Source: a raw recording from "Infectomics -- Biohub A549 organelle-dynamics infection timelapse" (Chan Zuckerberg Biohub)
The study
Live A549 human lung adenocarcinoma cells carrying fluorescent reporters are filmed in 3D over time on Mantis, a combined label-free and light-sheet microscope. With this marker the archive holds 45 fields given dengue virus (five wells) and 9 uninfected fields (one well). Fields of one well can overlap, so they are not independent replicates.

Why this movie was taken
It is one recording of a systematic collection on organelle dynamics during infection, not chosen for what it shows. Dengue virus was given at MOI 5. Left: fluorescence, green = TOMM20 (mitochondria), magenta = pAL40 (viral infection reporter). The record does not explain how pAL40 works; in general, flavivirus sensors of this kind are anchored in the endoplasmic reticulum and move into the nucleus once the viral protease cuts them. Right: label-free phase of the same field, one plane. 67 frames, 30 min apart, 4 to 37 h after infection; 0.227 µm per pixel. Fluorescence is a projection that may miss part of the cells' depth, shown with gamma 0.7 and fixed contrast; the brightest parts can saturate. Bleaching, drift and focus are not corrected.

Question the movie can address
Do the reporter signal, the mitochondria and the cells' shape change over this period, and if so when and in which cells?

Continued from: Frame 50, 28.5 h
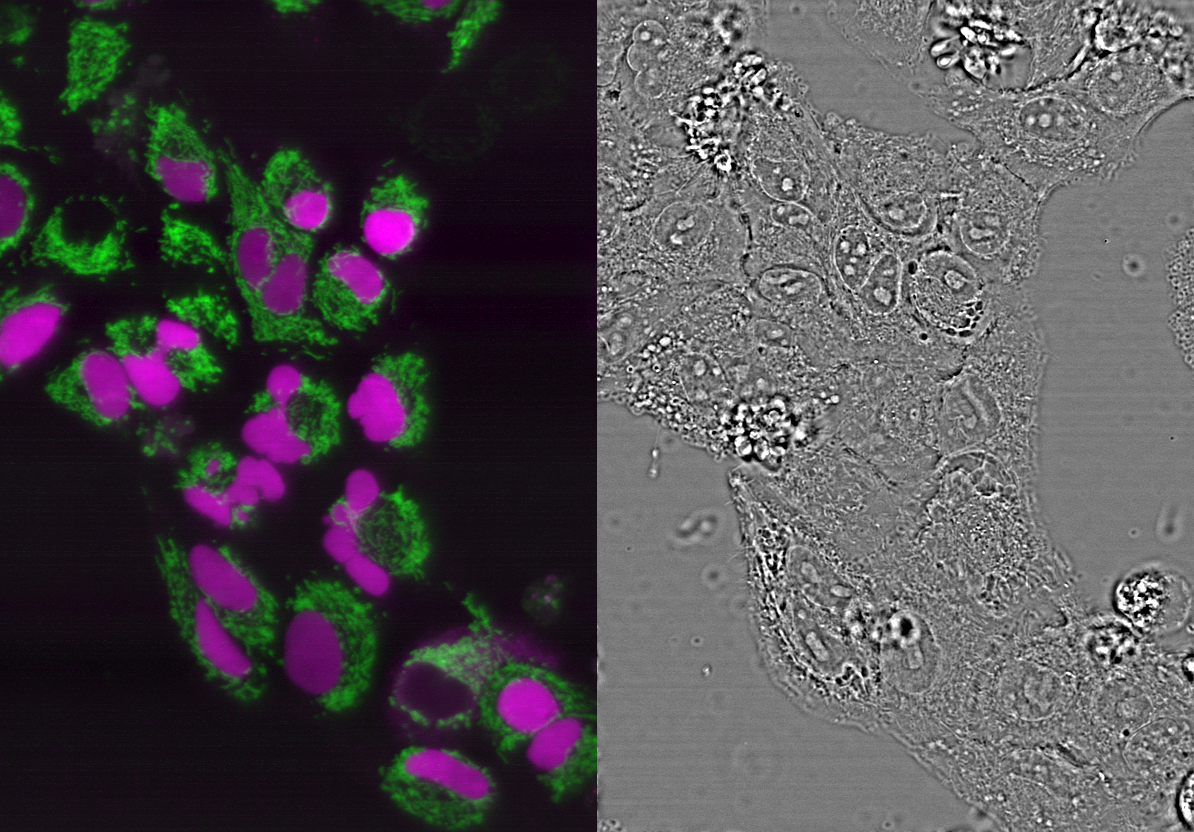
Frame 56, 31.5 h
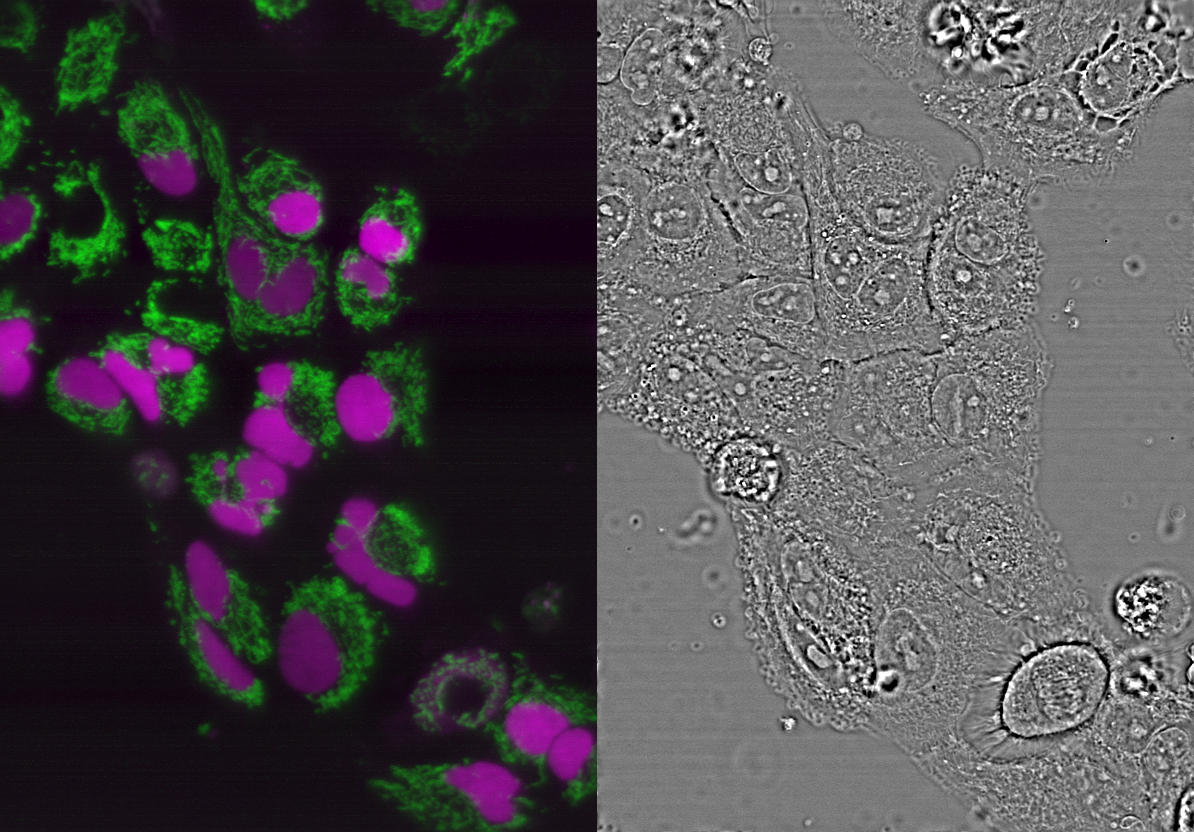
The long-lived lower-cluster cell with a dark nucleus is probably entering mitosis. It stays flat through 31 h, then within 30 minutes rounds into a smooth, unblebbed oval on retraction fibres, its mitochondria and cytoplasmic pAL40 ringing a dark centre. Death-associated retraction is less likely but possible. If daughters form, their nuclear reporter will help separate blocked import from uncut sensor.

Nuclear lobing is proving dynamic. On the strand's right side, one lobed nucleus has separate-looking lobes that broaden into a crescent around its mitochondrial mass, while the right-edge nucleus, already compact and only shallowly notched, ends slightly rounder. Meanwhile, the right-hand pair's lower nucleus and one at the left become more indented. These changes occur without cytoplasmic flooding by pAL40, suggesting shifting mechanical forces rather than permanent damage.

At 29 h, the dead middle-strand cell shows small pAL40 beads that soon fade, resembling apoptotic nuclear fragments. The pAL40-poor cells stay dark, and mitochondria elsewhere remain largely threadlike.

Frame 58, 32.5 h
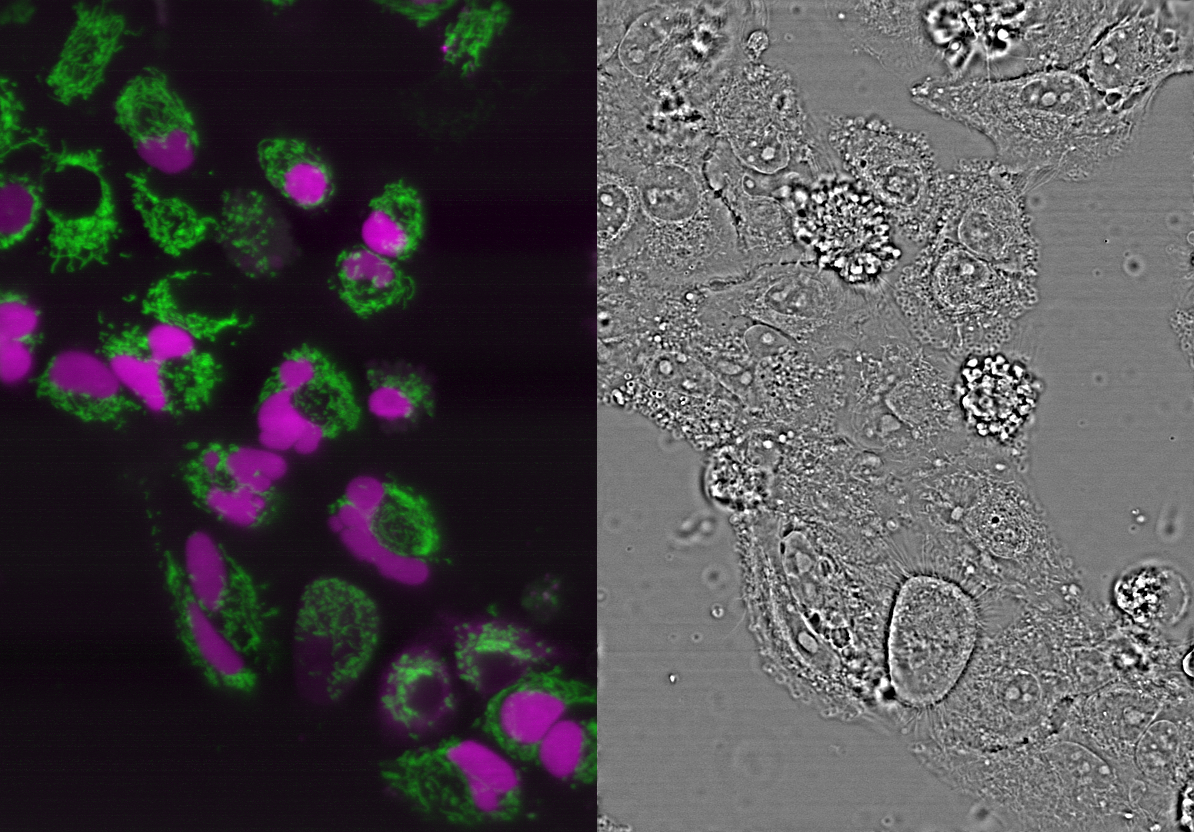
The lower-cluster cell with the dark nucleus was entering mitosis: by 32 h it is two flattening daughters with interphase-like nuclei. Both keep pAL40 in the cytoplasm around mitochondria while their nuclei stay dark at 32.5 h, although earlier reporter-positive daughters usually refilled within an hour. This favours uncut, membrane-held sensor over a cleaved pool denied import, but slow import is not excluded.

Two reporter-positive cells meanwhile collapse separately. A large cell with two nuclear profiles is refractile and blebbed by 32 h, its mitochondria broken into short pieces and its dim nuclear pAL40 still visible; that signal is lost by 32.5 h. The smooth-nucleated right-edge cell collapses by 32.5 h around a shrunken, still-bright nucleus. Cytoplasmic collapse again precedes reporter loss, as in apoptosis.

The smooth-nucleated lower-strand cell rounds without blebbing on retraction fibres, its mitochondria dispersed and pAL40 reduced to faint haze, probably entering mitosis. Strongly lobed neighbours survive, and the pAL40-poor cells stay dark.

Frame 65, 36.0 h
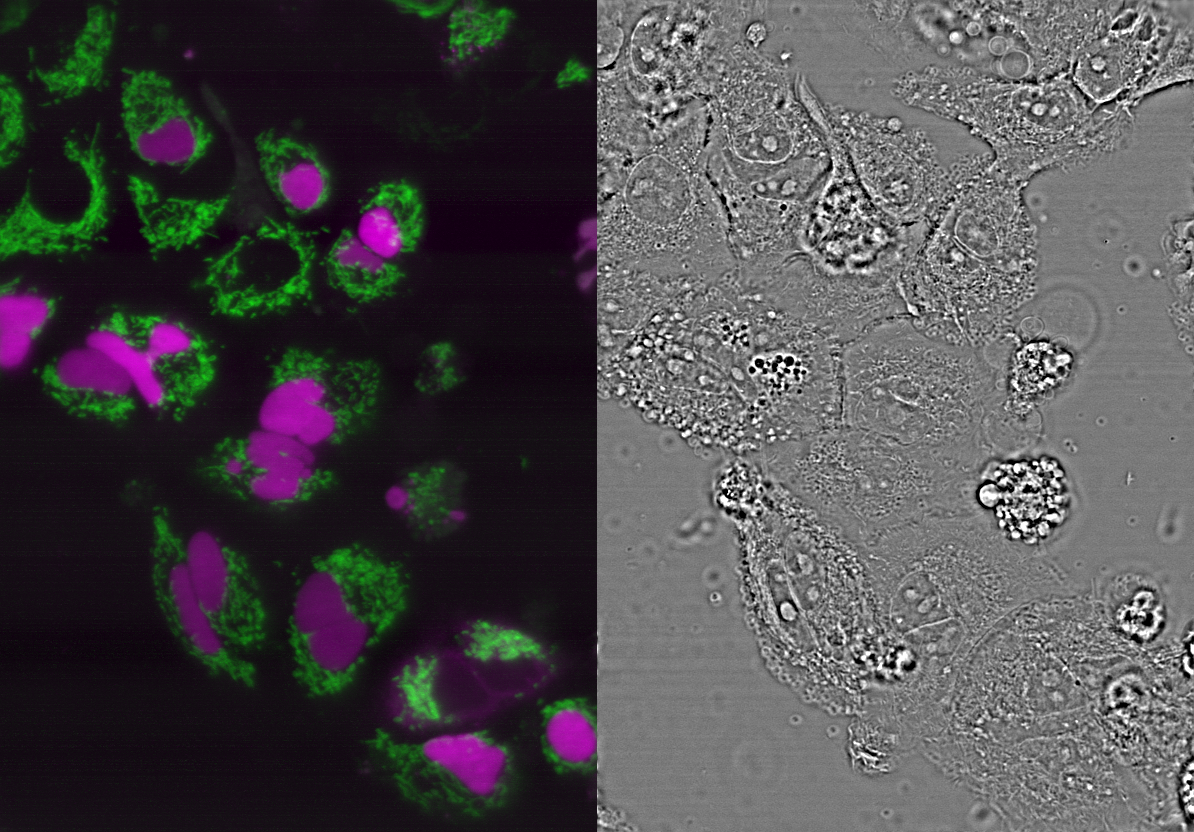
Death now reaches a strongly lobed cell, so lobing no longer marks survivors. The lower-strand cell whose nucleus curved around its mitochondrial mass is intact at 34 h; by 35 h it is a refractile, blebbed body with pAL40 in separate beads, resembling apoptotic nuclear fragmentation. One of the bright lower-right pair is already a blebbed mass at 33 h with its nuclear pAL40 still bright; by 33.5 h only a small, dimmer fragment is left, so cytoplasmic collapse again comes first. The earlier right-edge corpse, its pAL40 fading, swells pale balloons by 35 h, suggesting secondary membrane failure.

The rounded lower-strand cell divides by 33 h, and both daughters refill their nuclei. By 35 h one large mitochondrial territory surrounds what looks like two abutting nuclei, so cytokinesis probably regressed into a binucleate cell, though overlap is possible.

The dark-nucleus daughters still hold pAL40 mainly outside their nuclei and gather their mitochondria into caps like their parent's, favouring uncut sensor over slow import. A middle-strand nucleus draws in its lobes, while a neighbour accumulates dark vesicles, perhaps vacuoles, in its mitochondrial zone. The pAL40-poor cells stay dark with threadlike mitochondria.

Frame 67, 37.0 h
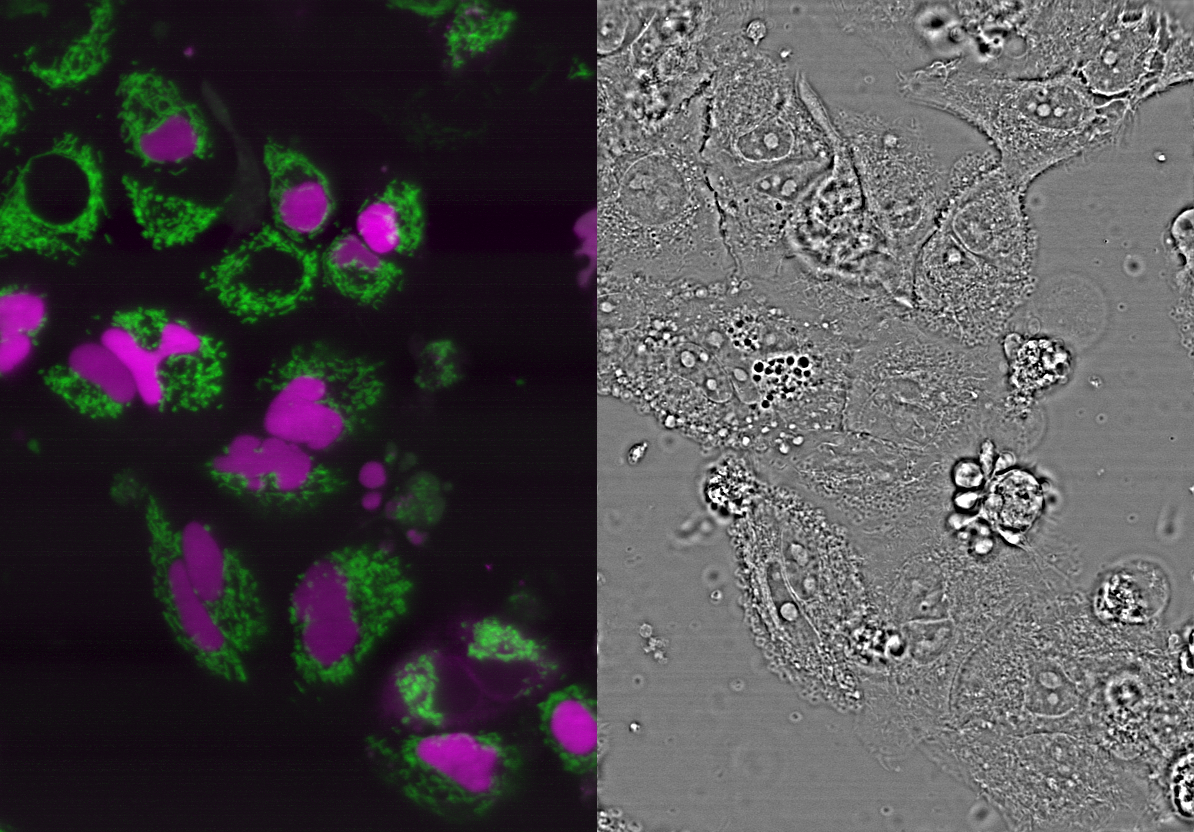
The lobed lower-strand cell that died by 35 h is now breaking into apoptotic bodies. Its blebs enlarge by 36.5 h, and by 37 h smooth bodies cluster around a central remnant. pAL40 beads lie outside the remaining TOMM20 haze, as if nuclear fragments are packaged apart from mitochondrial debris. Their brightness suggests that at least some membranes still hold protein. A nearby older corpse swells a pale balloon, probably secondary membrane failure.

In living middle-strand cells, one nucleus broadens and draws in a small lobe, while its branched neighbour's bar and knob become visibly joined. Neither floods its cytoplasm with pAL40, so their envelopes hold. Large dark vesicles persist beside the branched nucleus, without collapse.

The dark-nucleus daughters still hold cytoplasmic pAL40 about five hours after division, further weakening slow import as the explanation. The pAL40-poor cells stay dark. Strong reporter activation thus ends with very different fates, and surviving cells' mitochondria remain largely threadlike.

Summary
At 4 h the A549 cells form a cohesive strand, with pAL40 as a haze and puncta around threadlike TOMM20-labelled mitochondria and no nuclear concentration. If pAL40 is a usual ER-anchored sensor, dengue protease frees it to enter the nucleus. Nuclear signal rises faintly by 7 h, clearly in some cells by 9-10.5 h, and in most by about 15 h, close to the roughly 8 h onset and 14 h half-maximum of a published dengue sensor of this kind [PMC9640912]. Cells with nuclear reporter still divide (11.5-15, 26-27.5 and 33 h): pAL40 disperses at mitosis and refills daughter nuclei, usually within an hour, probably by reimport.

From about 16 h, middle-strand nuclei become lobed around rounded mitochondrial baskets, and some release pAL40 and recover it without dividing. Death begins at 12 h, recurs from 15.5 h and continues to the end, with blebbing and fragmentation resembling apoptosis. Reporter activation therefore precedes division, prolonged survival or death. A few cells stay pAL40-poor, and one lineage keeps the reporter outside its nuclei.

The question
This movie answers it largely for the reporter and partly for the rest. The reporter clearly changes: nuclei are dark at 4 h, bright in many cells at 13.5 h and in most at 20 h, at different times in neighbours. The area of smooth, nuclear-type pAL40 grows from about 2% of the field at 7 h to 10% at 20 h. It grows likewise in dengue fields from two other wells, but in two uninfected fields of one well it falls to about 1% or less and nuclei stay dark to 37 h, so the nuclear switch goes with infection. Shape changes through division, through nuclear lobing (20, 28.5 and 37 h) and through collapse of individual cells (12, 16, 24, 28.5, 32.5 and 35 h); the area occupied by fluorescent cells shrinks from 40% to 25% of the field, while both uninfected fields end fuller than they began. Mitochondria disperse at mitosis, gather around nuclear lobes and clump in dying cells, but stay largely threadlike in living interphase cells; subtle fragmentation would need measurement. TOMM20 dims in uninfected fields too, so its fading is not a sign of infection. The exact reporter mechanism is undocumented, individual deaths cannot be assigned to virus, and dim cells may be uninfected or simply lack sensor.

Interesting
1. Nuclei lobe around mitochondrial baskets, and the finger-lobed nucleus clearly leaks pAL40 into its cytoplasm three times (18.5, 22.5 and 26.5 h), losing from about a quarter to a half of its brightness, with a fainter haze at 19.5 h, each time recovering without division. Replication membranes could be crowding and weakening the envelope, as Zika gathers such membranes beside the nucleus [PMC10754076]; against this, dengue 2 stayed evenly spread through the cytoplasm in Vero cells [PMC5915449]. I am confident of the leaks, moderately of rupture, and unsure of the cause. Staining for NS3, double-stranded RNA, lamin and Golgi, with a BAF or ESCRT-III repair reporter, would test this.

2. One lower-cluster cell keeps pAL40 outside its nucleus, with capped mitochondria, and divides by 32 h; both daughters do the same to 37 h, as uninfected cells do with their reporter. An inherited absence of protease activity is plausible, with moderate confidence. Viral RNA staining and a cleavage blot or uncleavable sensor would separate it from failed import.

3. In several deaths, the cytoplasm collapses before nuclear pAL40 is lost (24, 28.5, 32.5 and 33.5 h), and neither reporter activation nor lobing predicts who dies. The sequence is fairly secure, the trigger unknown. A caspase-3 reporter, a membrane-integrity dye, and caspase and protease inhibitors, compared with uninfected fields, could identify it.

